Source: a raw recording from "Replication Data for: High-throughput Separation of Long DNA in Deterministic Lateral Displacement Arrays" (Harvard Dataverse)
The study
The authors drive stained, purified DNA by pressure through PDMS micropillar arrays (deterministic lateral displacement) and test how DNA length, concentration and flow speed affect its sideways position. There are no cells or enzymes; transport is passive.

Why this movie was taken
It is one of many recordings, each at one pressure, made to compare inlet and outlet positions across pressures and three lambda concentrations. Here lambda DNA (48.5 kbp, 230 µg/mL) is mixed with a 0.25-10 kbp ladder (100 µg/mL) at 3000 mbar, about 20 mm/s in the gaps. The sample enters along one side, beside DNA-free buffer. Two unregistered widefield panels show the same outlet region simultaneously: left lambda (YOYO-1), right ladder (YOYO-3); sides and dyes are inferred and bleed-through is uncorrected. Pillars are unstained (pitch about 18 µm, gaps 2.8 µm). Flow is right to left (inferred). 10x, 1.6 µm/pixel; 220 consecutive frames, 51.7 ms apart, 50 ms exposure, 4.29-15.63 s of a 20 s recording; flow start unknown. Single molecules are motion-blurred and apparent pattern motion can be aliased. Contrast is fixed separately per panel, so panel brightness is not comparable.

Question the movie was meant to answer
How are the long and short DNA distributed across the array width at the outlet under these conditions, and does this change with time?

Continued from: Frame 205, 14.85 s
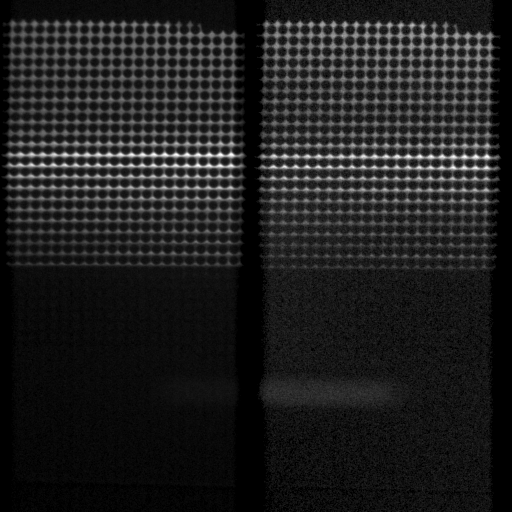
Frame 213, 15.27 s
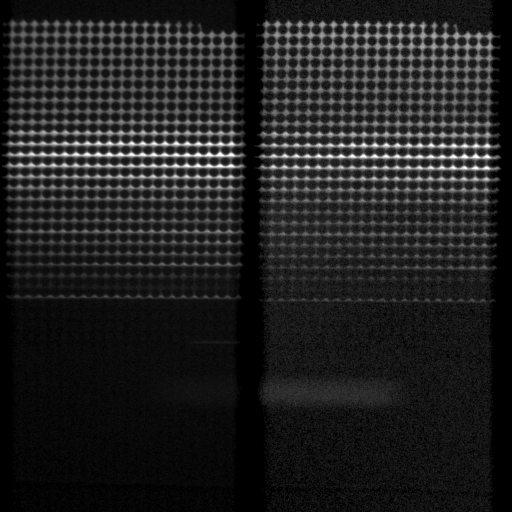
The DNA stream throws its outermost strand three lanes farther out while the crest shifts slightly toward the DNA-rich edge, so the two ends again move oppositely. At 14.91 s faint DNA enters the three lanes beyond the old tail limit, strongest upstream, but by 15.06 s it has mostly gone. Delivery resumes at 15.11 s, reaching the third lane only in the upstream half. By 15.22 s that lane carries a distinct strand past every visible pillar while the lanes inside it thin. The strand remains at 15.27 s, weaker, as the former limiting lane refills, leaving poor lanes between. The crest gains DNA in its inner lane and loses it on its outer flank. Repeated folding upstream still fits, by elastic waves or an unsteady inlet.

At 15.27 s a thin lambda streak reaches only about four pillars in, four lanes beyond the strand. It is probably a small aggregate caught entering as the exposure ended. Ladder shows no clear counterpart, perhaps because it is too faint, but ladder copies the strand and crest, so no length separation emerges.

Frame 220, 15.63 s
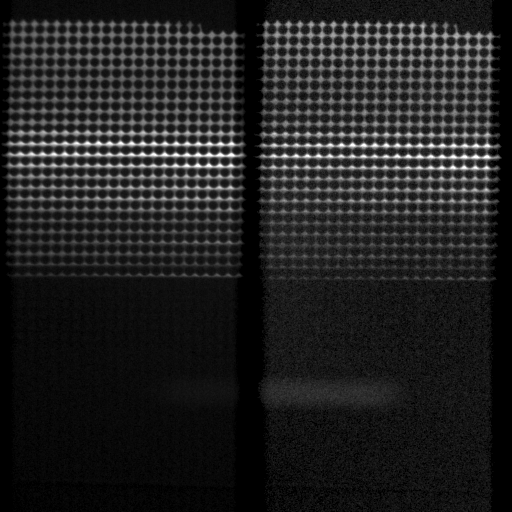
The DNA distribution narrows as the outermost strand disappears while the crest holds nearly the same peak lanes. That strand has nearly gone by 15.32 s, so its delivery stopped within about one exposure. By 15.47 s the tail ends sharply two lanes inside it, and that limit then holds to 15.63 s while the DNA in the limiting lane weakens and recovers. The crest weakens at 15.53 s, then regathers, while its outer flank has filled by one or two lanes. Elastic folding or an unsteady inlet still fit.

The lambda streak entering at 15.27 s continues in the same lane at 15.32 s, in the downstream part of the view, which supports a small aggregate carried along its lane. Another faint one crosses at 15.42 s, two lanes nearer the DNA, in the lane used by the bright aggregates of 13.77 and 14.13 s.

Across the recording, DNA kept fluctuating around one broad layout without settling. Ladder followed lambda's movements almost throughout and peaked in the same lanes, so short and long DNA leave poorly separated here. The one lasting difference is that ladder is relatively stronger, up to nearly twofold, toward the DNA-rich edge. Bleed-through and the unseen inlet limit that conclusion.

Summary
Pressure carries stained lambda and ladder DNA passively through a pillar array that displaces large objects sideways. At about 20 mm/s lambda is probably stretched, and at 230 µg/mL its molecules probably overlap (PMC10893274), so the fluid may behave elastically. From 4.29 to 15.63 s, DNA kept one broad layout at the outlet: nearly steady lanes along the DNA-rich edge, a mid-array crest and a fluctuating tail beside DNA-free buffer.

The crest's peak wandered over about five lanes, slowly, keeping its position for roughly 0.4 s; it lay nearest the DNA-rich edge at 12.06-12.11 s and farthest out near 14.4 s. The tail limit jumped by several lanes, often within 50-100 ms. The two moved almost independently, sometimes apart (5.22, 10.24, 11.49 s), sometimes together (10.76, 15.63 s) or both outward (14.44 s). Thin strands entered from upstream and ran beyond poorer lanes (9.68, 11.49, 12.21, 15.22 s). These changes probably arose upstream, from elastic instability or an unsteady inlet. Compact aggregates crossed at 13.77-13.82, 14.13-14.28 and 15.27-15.42 s without changing lane.

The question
The movie answers this partly. Long and short DNA share nearly the same outlet distribution: both fill the DNA-rich edge, peak in the same mid-array lanes and fade toward the buffer side (4.29, 8.07, 15.63 s). Ladder even copies lambda's isolated strands (11.49 s; faintly at 12.83 s), so separation by length is poor. It is not absent: relative to the crest, ladder is nearly twice as strong as lambda along the DNA-rich edge, as if some short DNA were displaced less. The distribution changes from frame to frame, but shows no lasting drift over 11 s.

Bleed-through is uncorrected, although the aggregates, bright in lambda but dim in ladder, suggest it makes up at most about a quarter of the crest's ladder signal. Without inlet profiles, displacement cannot be measured. Recordings of the same mixture at 10 and 100 mbar change far less from frame to frame (1-2% in the crest, against about 10% here), so the unsteadiness grows with flow speed; an inlet fluctuation carried by slower flow would also look slower.

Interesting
1. DNA strands cross the view beyond DNA-poor lanes, while crest and tail move independently. Upstream flow may repeatedly fold sample into buffer; in other pillar arrays elastic DNA waves form after about 50 rows (PMC10893274) and mix neighbouring streams (PMC10603618). The pattern is clear; an elastic cause is only probable. Enriched patches also travelled down the crest at only 1-2 mm/s (12.21-12.32, 12.68-12.83 s), while the flow replaces most of the view between frames. Test: image the inlet and mid-array at high speed, dilute lambda, and run ladder alone at equal pressure.

2. DNA fills the spaces around pillars evenly near the DNA-rich edge, but forms scalloped, one-sided streams from the crest outward. This could mark a change from DNA following the flow to DNA pressed along bumping paths, or incomplete mixing with buffer. The contrast persists; its meaning is uncertain. Test: higher magnification with short exposures, comparing lambda with unentangled DNA and tracer beads.

3. Rare compact objects keep their lanes while surrounding DNA fluctuates; two bright, relatively lambda-rich ones and a fainter one used the same lane. Lambda may aggregate and be bumped like rigid particles to a set position. Lane-keeping over some 20 pillars is weak evidence, because with a 1/50 row shift flow-following particles rarely change lane either; their composition is tentative. Test: single-dye controls, filtered samples and tracking along the whole array.

